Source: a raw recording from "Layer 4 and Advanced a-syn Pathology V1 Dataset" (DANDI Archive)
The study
Alpha-synuclein preformed fibrils (PFFs), which seed Lewy-like aggregates, were injected into mouse primary visual cortex (V1), and neuronal calcium was imaged there in vivo, in layer 4 at 3-6 months after injection and in other mice at a later stage.

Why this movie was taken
It is one of many runs collected to follow V1 activity after injection. It shows live Scnn1a-Cre:GCaMP8s mouse 1419, 3 months after injection; the file does not say whether it got fibrils or was a control. The run is labelled DG, read as drifting gratings; stimulus times are not stored. Two-photon imaging of GCaMP8s, targeted mainly to layer 4 excitatory neurons; it brightens when they fire and does not label aggregates. Left: fluorescence, fixed contrast. Right: same field, dF/F above each pixel's 30th percentile in this clip, 0% (black) to +60% (white); fine speckle is noise, embossed edges are tissue motion. The clip is a 59.6 s excerpt, 150 frames about 0.4 s apart, each averaging 4 raw frames (10 Hz), so faster events are blurred. Frames were rigidly aligned (largest shift 1 px), smoothed and downsized. Scale not recorded; the picture may be rotated or mirrored.

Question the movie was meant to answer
Which labelled neurons, if any, change in fluorescence during the visual stimulation run, when, and are any changes shared across the field?

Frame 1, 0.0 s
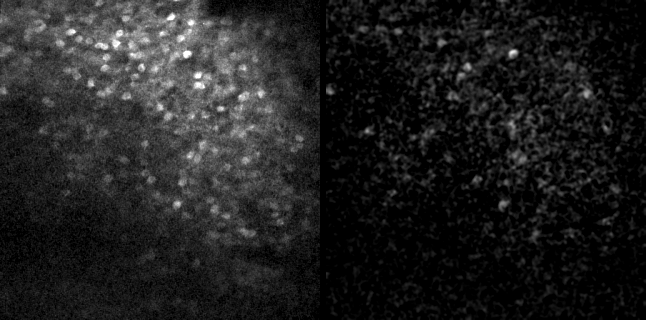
Layer 4 excitatory neurons in mouse V1 receive visual drive from the dorsal lateral geniculate thalamus, sharpen it through recurrent excitation and local inhibition, and pass it mainly to layer 2/3. When such a cell fires, calcium enters its soma and GCaMP8s brightens, then fades over a few hundred milliseconds, so one averaged frame merges several spikes. In other V1 studies, drifting gratings drive subsets of neurons according to orientation and direction, while arousal or locomotion shifts whole populations. This run asks which pattern appears here. Alpha-synuclein seeding could alter either one, but this mouse's treatment is unknown and aggregates are unlabelled.

At this moment the population is sparsely active. Dozens of somata sit in a band of glowing neuropil, yet only one stands well above its own baseline, with a few others, including an adjacent pair, moderately raised. Most bright cells are barely elevated, so their brightness probably reflects indicator level or resting calcium rather than current firing. The neuropil shows at most faint patches and no field-wide rise. The dim remainder of the field probably lies outside the focal layer or expresses little indicator, and the sharp dark notch at the edge may be a vessel's shadow; neither implies cell loss.

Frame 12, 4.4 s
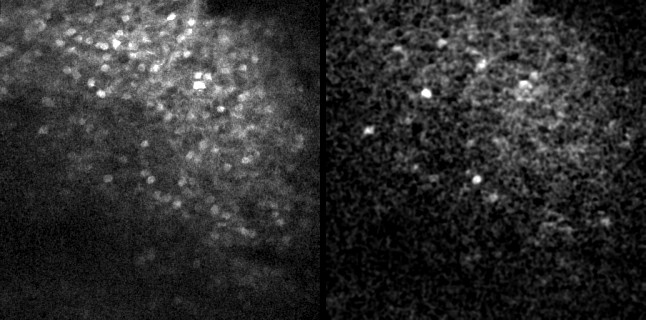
The layer 4 network passes through two brief episodes of shared activity, separated by near silence. The first is clear at 1.6 s, when the neuropil brightens broadly, one neuron in the bright cluster fires strongly and a distant adjacent pair joins. The diffuse signal has mostly gone by 2.4 s, but the cluster neuron and one of the pair stay bright, then fade almost to baseline by 3.6 s. They probably kept spiking briefly after the common input weakened.

By 4.4 s the neuropil has risen again with a partly different set of somata: the pair's neuron returns, the cluster is active again, and two previously quiet cells light up. Shared thalamic or recurrent drive recruiting different subsets would fit, as would an arousal change; slight axial movement could add to the diffuse rise, but less easily explains such selective somata. Against the quiet at 3.6 s, the faint patches at 0.0 s were probably a weak diffuse elevation.

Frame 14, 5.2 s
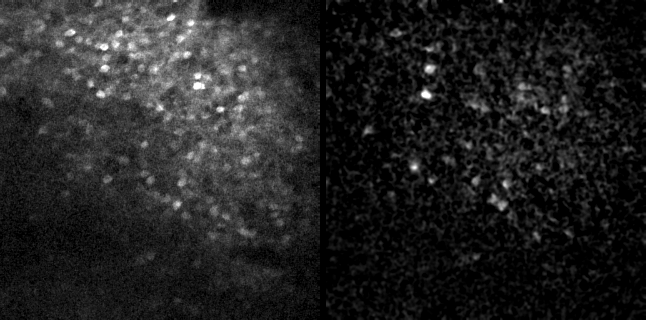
The layer 4 network is leaving its second shared episode, but firing continues in a changing set of neurons. The diffuse neuropil signal, from many dendrites and axons, drops by more than a third by 4.8 s and stays modest at 5.2 s; the bright cluster fades with it. One of the cells that lit up at 4.4 s, at the inner edge of the labelled band, stays at or near the +60% ceiling throughout. GCaMP8s normally fades within a few hundred milliseconds, so this cell is probably still spiking rather than merely clearing calcium.

Other neurons take turns. The pair's neuron and the other cell that lit up at 4.4 s, in the dim zone, are still raised at 4.8 s and clearly weaker by 5.2 s, while a soma near the pair peaks at 4.8 s. By 5.2 s, a neuron beside the persistent cell and another farther into the dim zone have become active. This staggered recruitment argues against axial movement as the main cause of the somatic signals. Differences in stimulus preference or local recurrent input could explain it, but without stimulus times, tuning cannot be assigned.

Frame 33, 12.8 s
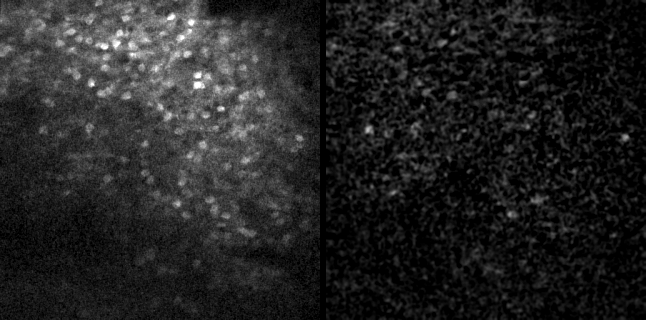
The layer 4 network falls nearly silent at 5.6-6.4 s, is shared-active again at about 7.2-8.8 s, then makes two brief, broad rises at 10.0 and 12.4 s with near silence between them. The persistent inner-edge neuron has faded to a weak trace by 6.4 s, consistent with its firing winding down.

Who fires changes within each episode. At 7.2-7.6 s the bright cluster rises with the neuropil and an inner-band neuron responds strongly. By 8.8 s that neuron is much weaker, while the inner-edge neuron and the dim-zone cell last active at 5.2 s are raised together again. This suggests a common input or similar preference, though one repeat cannot establish an ensemble. At 10.0 s another inner-band neuron leads a diffuse rise of about 15%, similar to that at 1.6 s. The field is then almost dark at 10.8-11.6 s.

At 12.4 s the neuropil brightens just as broadly, and by 12.8 s only part of it remains. Its dark spots lie on bright cell bodies that did not brighten themselves, as expected when neuropil lights up around silent somata; a small sideways shift probably adds the streaks. One neuron at each side of the field is active. The broad rises from 1.6 to 12.4 s come 2.4-2.8 s apart, which repeated stimuli could produce, but no stimulus record tests this.

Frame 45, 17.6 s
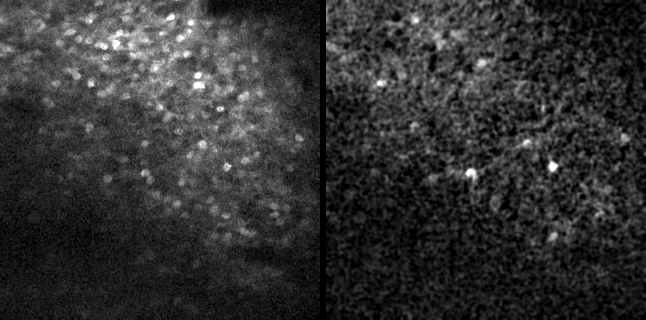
The layer 4 network completes a weak shared episode, falls nearly silent, and builds toward a broader one. At 13.6 s the neuropil rises moderately and one neuron of an adjacent pair, the pair noted earlier, fires strongly; by 14.4 s only its fading signal remains.

Individual cells also fire without the population. The neuron at the field's edge, raised at 12.8 s, is strongly active at 15.2-15.6 s while the neuropil stays quiet, and it remains raised, though less, through 17.6 s. This fits selective drive to that cell.

The neuropil rises at 16.4 s, dips only partly at 16.8 s, and by 17.6 s has brightened across most of the labelled band. The other member of the pair now dominates, alongside a previously quiet neuron and several scattered somata. Neighbours therefore differ in timing, probably through different inputs or tuning. Shared visual drive or arousal could cause the diffuse rise. A slight sideways shift sharpens thin edges within it, but the bright somata keep their contrast, so a loss of focus is an unlikely main cause.

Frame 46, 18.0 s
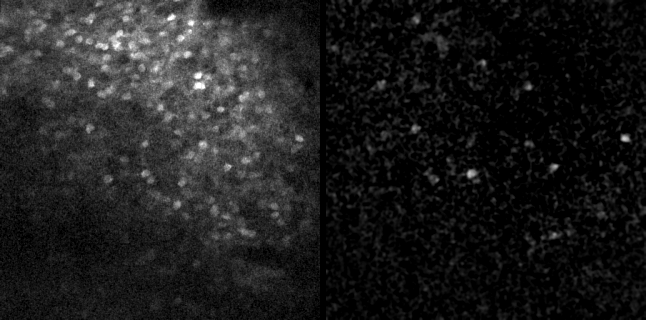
The layer 4 network drops out of its shared episode within one frame, while a few neurons stay active. The diffuse neuropil signal that covered the labelled band at 17.6 s has fallen to about a fifth of its peak. Such a loss in 0.4 s is within reach of GCaMP8s, whose half-decay in mouse V1 had a median of 0.14 s and an upper quartile of 0.24 s [PMC10060165], provided that common input stops abruptly. Slight sideways motion probably explains the thin edges that vanish with it, but need not explain the broad rise.

The somata do not follow the neuropil together. The dominant neuron of the pair dims but stays clearly raised, while several co-active cells, including the other strong responder, fade further, consistent with calcium clearing after firing stops. The edge neuron active since 15.2 s instead holds its level unchanged, so it stands out as the neuropil falls around it; it is probably still spiking. A soma in the bright cluster emerges modestly. These different courses point to cell-specific firing, probably from different inputs or tuning.

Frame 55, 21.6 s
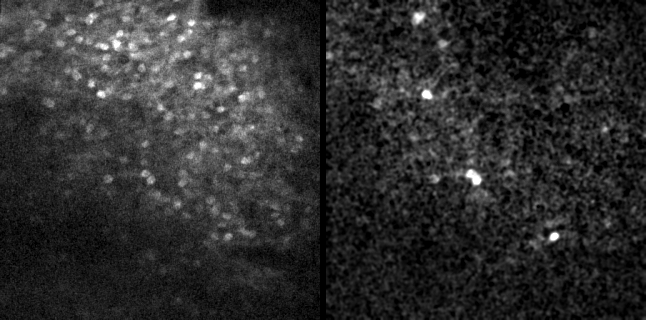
The layer 4 network falls nearly silent at 18.4 s, then passes through repeated modest shared rises before recruiting a few cells strongly. The edge neuron dims at 18.4 s but climbs again through 19.6 s, so it is firing in repeated bouts rather than one short burst. At 19.2 s the neuropil rises and the pair's dominant neuron reactivates with a nearby cell. At 20.0 s both remain raised while a neuron at the margin of the dim zone peaks. The neuropil rises again at 20.4 s as these somata ease, and only weak signals remain at 20.8 s.

By 21.6 s both members of the pair are strongly raised, alongside three widely separated neurons that were quiet or weak at 20.8 s, one of them the inner-edge cell that persisted at 4.4-5.2 s. The pair's earlier differences in timing therefore do not mean separate inputs throughout; the two cells probably share some drive. The moderate diffuse rise fits common visual or arousal-related input.

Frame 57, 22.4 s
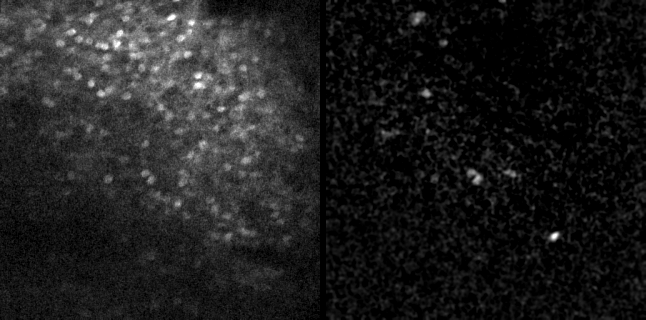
The layer 4 network winds down from its shared episode, with little new recruitment. The diffuse neuropil signal weakens at 22.0 s and has almost gone by 22.4 s, so dendrites and axons carry less common activity. The strongly active neurons fade more gradually, as expected if spiking has mostly stopped and GCaMP8s is reporting calcium clearance. Their outlasting the diffuse rise also supports real firing over motion.

Within the pair, one member drops first while the other stays bright at 22.0 s, then both are comparably weak at 22.4 s. Shared drive at the onset therefore need not give identical firing afterward. The distant neuron near the band's far end remains strongly raised, either because it is still spiking or because it started from a higher peak hidden by the +60% ceiling.

A neuron beside the dim zone and another near the pair rise modestly at 22.0 s and weaken by 22.4 s, probably brief, late firing rather than a new episode.

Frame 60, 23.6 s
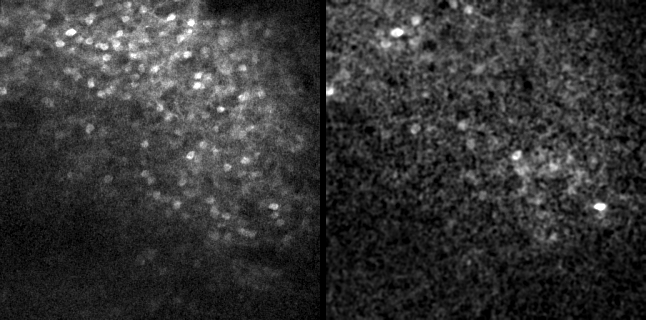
The layer 4 network falls nearly silent at 22.8 s, then enters another shared episode with a different set of strongly active cells. The far-end neuron outlasts the others, still raised at 22.8 s and dim by 23.2 s. Such a long signal favours some continued spiking after the last episode, though a clipped peak remains possible.

The new episode builds over two frames. At 23.2 s the neuropil rises weakly, with a slightly stronger patch toward the band's far end, and one dim-zone soma brightens as a ring, the pattern expected of GCaMP8s excluded from the nucleus. By 23.6 s the diffuse rise is broad and the patch stronger, probably from locally active dendrites and axons. Four widely separated neurons now respond strongly, one of them a second far-end cell, while the pair stays near baseline. Shared input therefore recruits different neurons from episode to episode, as changing stimuli or network state could. Most bright somata gain contrast during this rise, the opposite of what a loss of focus would give.

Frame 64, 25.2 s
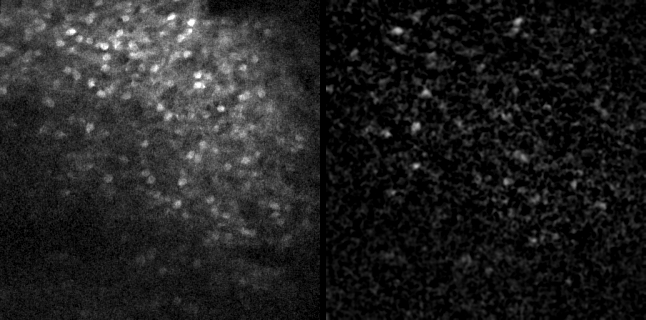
The layer 4 network, after only a partial dip, surges into the broadest shared rise so far and then falls nearly silent. At 24.0 s the neuropil weakens by about a quarter, while the second far-end neuron and another strong responder stay bright, the dim-zone ring soma strengthens and a cell deeper in that zone appears.

At 24.4 s the neuropil rises about 27% above its quiet level. The inner-edge neuron and adjacent cells beside the notch become strongly active, and most bright somata brighten too. The far-end neuron has begun to fade, so the broad input does not sustain its peak firing, whereas the other strong responder stays high. A changing stimulus could explain this partial handover, as could a shift in network state.

The diffuse signal falls through 24.8 s and is nearly gone by 25.2 s; the new responders fade more slowly, consistent with late spikes plus calcium clearance. The ring soma climbs to its highest level at 24.4 s and is still modestly raised at 25.2 s, probably through repeated firing. Because somatic contrast rises with the neuropil, a focal shift explains this episode poorly.

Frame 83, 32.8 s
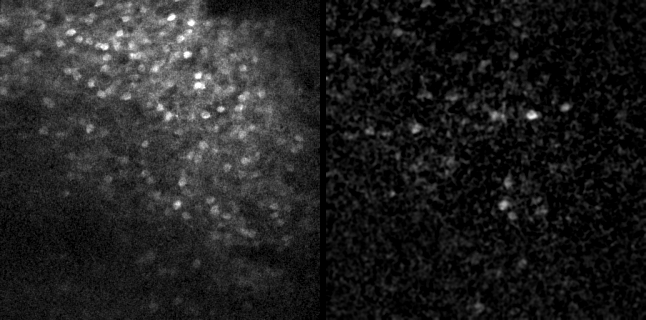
The layer 4 network stays quiet through 28.0 s, with isolated active neurons, then returns in two separate bouts of shared activity. During the quiet, one dim-zone neuron stays raised from 26.0 to 28.0 s and is strongest near 26.8 s, suggesting local or selective drive; streaked signals elsewhere at 27.6 s are more likely motion.

The neuropil rises weakly at 28.8 s without a dominant soma, as subthreshold or scattered input could produce. A mid-band neuron fires strongly but briefly at 29.6 s. By 30.4 s several somata respond strongly, including one at the field's edge, and the diffuse signal is stronger near the notch. The neuropil drops to near baseline at 30.8 s, so the input is interrupted, then rises again at 31.6 s. The edge neuron is still raised then, while one cell below the notch and another toward the outer margin dominate.

By 32.8 s those two have weakened and the neuropil is quiet, yet a mid-band neuron active since 31.6-32.0 s is at its strongest. At the dim-zone margin, activity shifts between two neighbours from 30.4 to 32.8 s. Changing stimulus, cell tuning or network state could explain this turnover.

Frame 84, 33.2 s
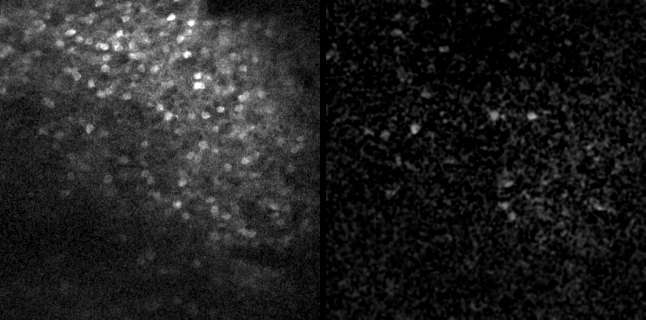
The layer 4 network stays in its lull, and the few active neurons mostly wind down without new strong recruitment. The mid-band neuron dims but remains clearly raised, while a weaker responder toward the outer margin falls to near baseline. At the dim-zone margin, the brighter of two neighbours also drops, leaving the two similarly weak. These declines fit calcium clearance after spiking slows, and the different end points probably reflect different starting peaks or a few late spikes.

Two cells do not follow this decline: a neuron beside the mid-band responder and one in the dim zone hold their modest signals. With neuropil this quiet, selective input could be sustaining their firing.

The neuropil is faintly raised toward the band's far end and darker near the notch. Local input is possible, but a streaked signal there and the opposite changes across the field make a slight focal shift at least as likely, so this is not clear evidence of a new shared episode.

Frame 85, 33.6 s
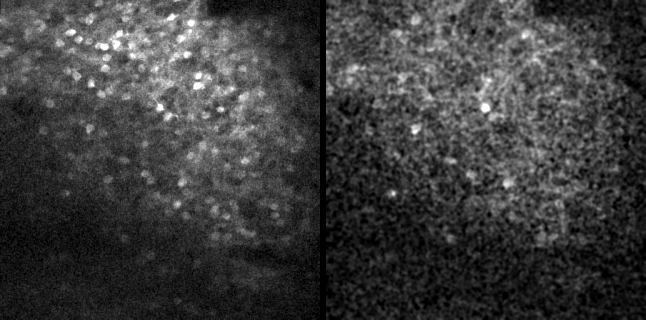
The layer 4 network leaves its lull abruptly and enters another broad shared episode. Within one frame the neuropil brightens across the labelled band, from about 5% to 25% above its quiet level, less in the outer dim zone and not in the notch, as expected if input reaches many labelled dendrites and axons together. Most bright cell bodies brighten as well and gain contrast, so a loss of focus is an unlikely cause.

One neuron at the dim-zone margin jumps from baseline to the strongest response, while its immediate neighbour, modestly active at 33.2 s, gains only about as much as the neuropil around it. Such unequal behaviour suggests different inputs or tuning. A thin raised streak beside the new responder could be an active dendrite or axon, but its connection is unclear. A neuron near the notch also switches on.

The mid-band neuron has lost most of its distinct signal, so its firing has probably ended. The dim-zone neuron stays active and brightens, bridging lull and episode. Several scattered somata in and along the dim zone also rise, so recruitment is widespread but selective.

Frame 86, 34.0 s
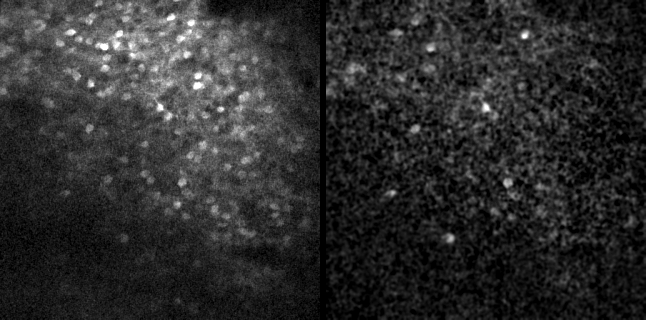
The layer 4 network comes down from the broad episode, while selected neurons keep firing or start late. The neuropil loses about half of its rise within this frame and remains moderately raised across the band. That pace is expected of GCaMP8s once common input weakens, so it does not require motion.

Somata separate into three groups. The dim-zone margin neuron dims slightly but still dominates, and a cell farther down the margin stays raised, consistent with late spikes or calcium clearance. Other responders in and beside the dim zone weaken, including the cell that bridged the lull. Against this decline, a neuron near the notch holds its strong signal, an inner-band cell rises slightly and stands out clearly, and a soma deep in the dim zone goes from weak to clearly raised. Their holding or rising as the neuropil falls points to cell-specific firing, probably from different inputs or tuning.

The streak beside the margin neuron has mostly faded while its soma remains bright, so it may belong to another cell or be a process whose calcium cleared faster.

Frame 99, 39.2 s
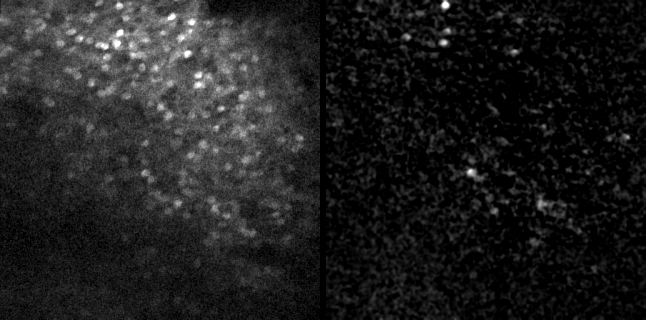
The layer 4 network shifts its firing among small groups on a moderately raised background, then enters another shared episode that recruits a few cells very strongly. By 34.8 s the dim-zone margin neuron has weakened to about two-thirds of its peak, while one dim-zone neuron and cells farther down the margin are strong. At 35.2-35.6 s activity favours cells beside the notch and one at the field's edge, with the diffuse rise greatest near the notch, suggesting regional rather than field-wide input.

After sparse firing at 36.8 s, when the neuropil is lower but not silent, it brightens broadly at 37.6 s by about 21%. An inner-band neuron and another at the field's border dominate, alongside several cells along the dim-zone margin, including one of the pair. Two thin processes spread from the border soma's neighbourhood at 37.6 and 38.0 s, the clearer one running toward the inner-band neuron but stopping short of it; they are probably calcium-filled dendrites of the border cell.

By 38.4 s the neuropil has fallen by about half, but both dominant neurons and the pair's neuron remain bright. They are weaker yet distinct at 39.2 s, when the background is low. Such slow decay suggests declining spikes beyond GCaMP8s clearance, though clipped peaks hide part of the decline.

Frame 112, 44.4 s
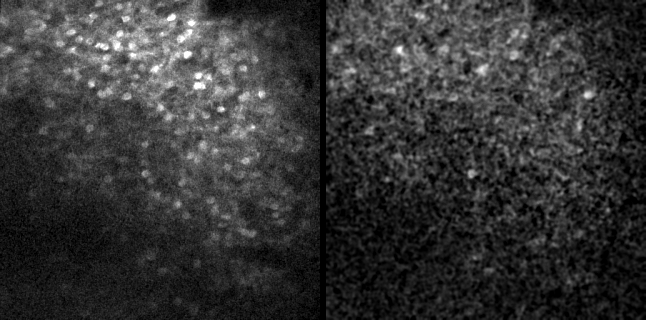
The layer 4 network goes quiet, re-engages a recent trio of neurons, then passes activity to other cells. By 40.8 s the border and margin neurons have faded to weak signals and the inner-band neuron no longer stands out, leaving scattered weak somata along the dim zone.

At 41.6 s the neuropil rises moderately and all three return: the margin neuron most strongly, the border neuron nearly as strongly and the inner-band neuron modestly. Their repeated co-activation about 4 s apart suggests shared drive or similar tuning, though two occurrences are few. At 42.8 s the field is exceptionally silent, yet the margin neuron remains bright, probably through continued spiking.

A largely quiet neuron farther into the band then becomes active at 43.2 s and peaks at 43.6 s, with little diffuse activity. By 44.4 s it has sunk toward a broad neuropil rise of about 20%, while three separate band cells lead and the margin neuron stays modestly raised. The bright somata gain contrast during this rise, so common activity explains it better than a focal shift.

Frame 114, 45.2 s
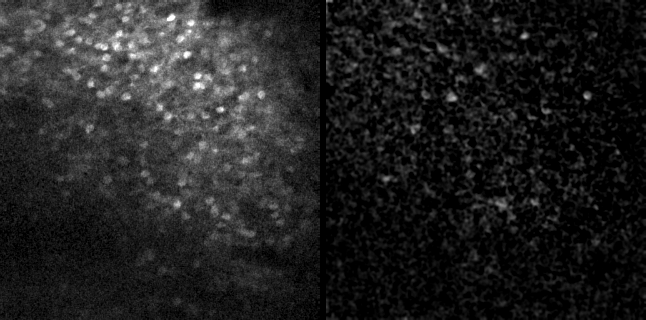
The layer 4 network leaves its broad episode in steps, with a few neurons that persist or start late. The neuropil loses about a third of its rise at 44.8 s, is down to less than half by 45.2 s, and is therefore low but not yet silent. This decline, spread over several frames, is slower than GCaMP8s clearance alone, so common input probably tapers rather than stopping at once.

The three leading band cells do not decay together. Two in the inner band dim at 44.8 s and are weak by 45.2 s, consistent with calcium clearance, whereas the one toward the outer margin remains distinct and may still be firing. Against the decline, a soma near the notch dips and partly recovers, standing out as the neuropil falls, and one along the dim-zone margin becomes clearer, suggesting cell-specific drive. Another neuron is raised mainly at 44.8 s.

A streaky patch farther down the margin at 45.2 s could be an active soma and process, but crescent-shaped edges elsewhere make slight motion plausible.

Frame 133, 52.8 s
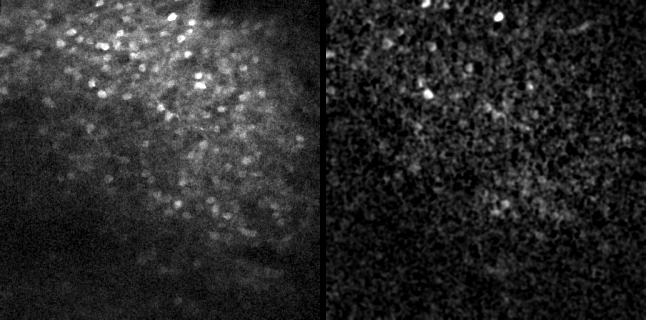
The layer 4 network reaches its quietest point at 46.0 s, then passes through a cluster of shared rises with different leading neurons, a pause, and a second shared period. By 47.2-47.6 s the neuropil rises most strongly toward the outer band, three neurons in the inner band respond strongly and two dim-zone cells join. Streaks in the diffuse signal suggest added motion. The neuropil peaks again at 48.4 and 49.2 s. The inner-band leaders fade, and one of two touching bright somata dominates from 48.4 s and stays raised past 51 s.

A neuron near the notch fires strongly from 49.2 s, starting with that shared rise, and keeps its signal through near silence at 50.0 s, when an outer-band cell is also becoming active. It stays near the ceiling through 52.8 s, too long for GCaMP8s clearance alone, so it is probably spiking repeatedly, independently of the population after its onset.

The neuropil is raised again at 51.2-52.8 s. The outer-band cell fades, and two cells at opposite field edges active at 51.6 s give way to the inner-edge neuron at the dim-zone margin and one at the border. Changing stimuli or local recurrent input could drive this turnover. A short curved signal farther along the margin may be an active dendrite.

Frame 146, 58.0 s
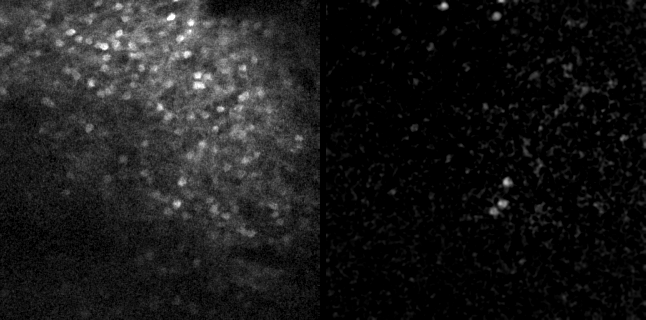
The layer 4 network enters another broad shared episode, shifts activity among small groups, then falls nearly silent after a weaker, more regional rise. At 53.6 s the neuropil brightens most in the inner band and near the notch, and an inner-band neuron and one below the notch take over from the inner-edge cell. Both stay very bright at 54.4 s after the neuropil has fallen, so their signals are not just diffuse contamination. The inner-band neuron dims by 55.2 s and is strong again at 55.6-56.0 s, so it fires in at least two bouts.

At 55.2 s a cell farther down the margin is brightest, joined by two dim-zone neurons; at least one of these is raised again at 57.2 s, when the neuropil rise favours the outer band and far end. The notch neuron weakens by 54.4 s, rebounds at 54.8 s and again at 56.4 s, supporting repeated bursts rather than slow clearance. The cell farther down the margin is raised in every frame from 53.6 s. At 58.0 s it and two near neighbours stand out against exceptional quiet, probably through shared local drive or similar tuning. Without stimulus times, visual drive and changes in network state remain inseparable.

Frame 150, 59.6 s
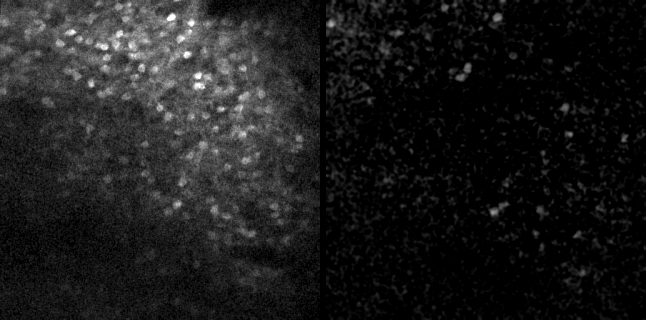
The layer 4 network stays in a low-activity state through the end of the clip, with firing passing among a few cells rather than building into a strong shared episode. At 58.4 s an inner-band neuron briefly leads as the dim-zone margin trio weakens. The neuropil rises faintly across the field at 58.8 s, then by 59.2 s remains mainly at one end of the band, where regional input or slight focal drift could sustain it.

Within the band, one soma is clear at 58.8 s and its immediate neighbours join by 59.2-59.6 s, suggesting shared local drive with staggered firing. The margin trio separates: two members fade while the third, initially weaker, becomes the brightest. Its shared drive therefore did not impose identical firing. A neuron near the notch stays raised throughout, probably by repeated spiking.

Across the clip, selective, shifting somatic responses are clear, and field-wide rises recur without any sign that a loss of focus produces the large ones. Neither can be assigned to gratings or fibril treatment.

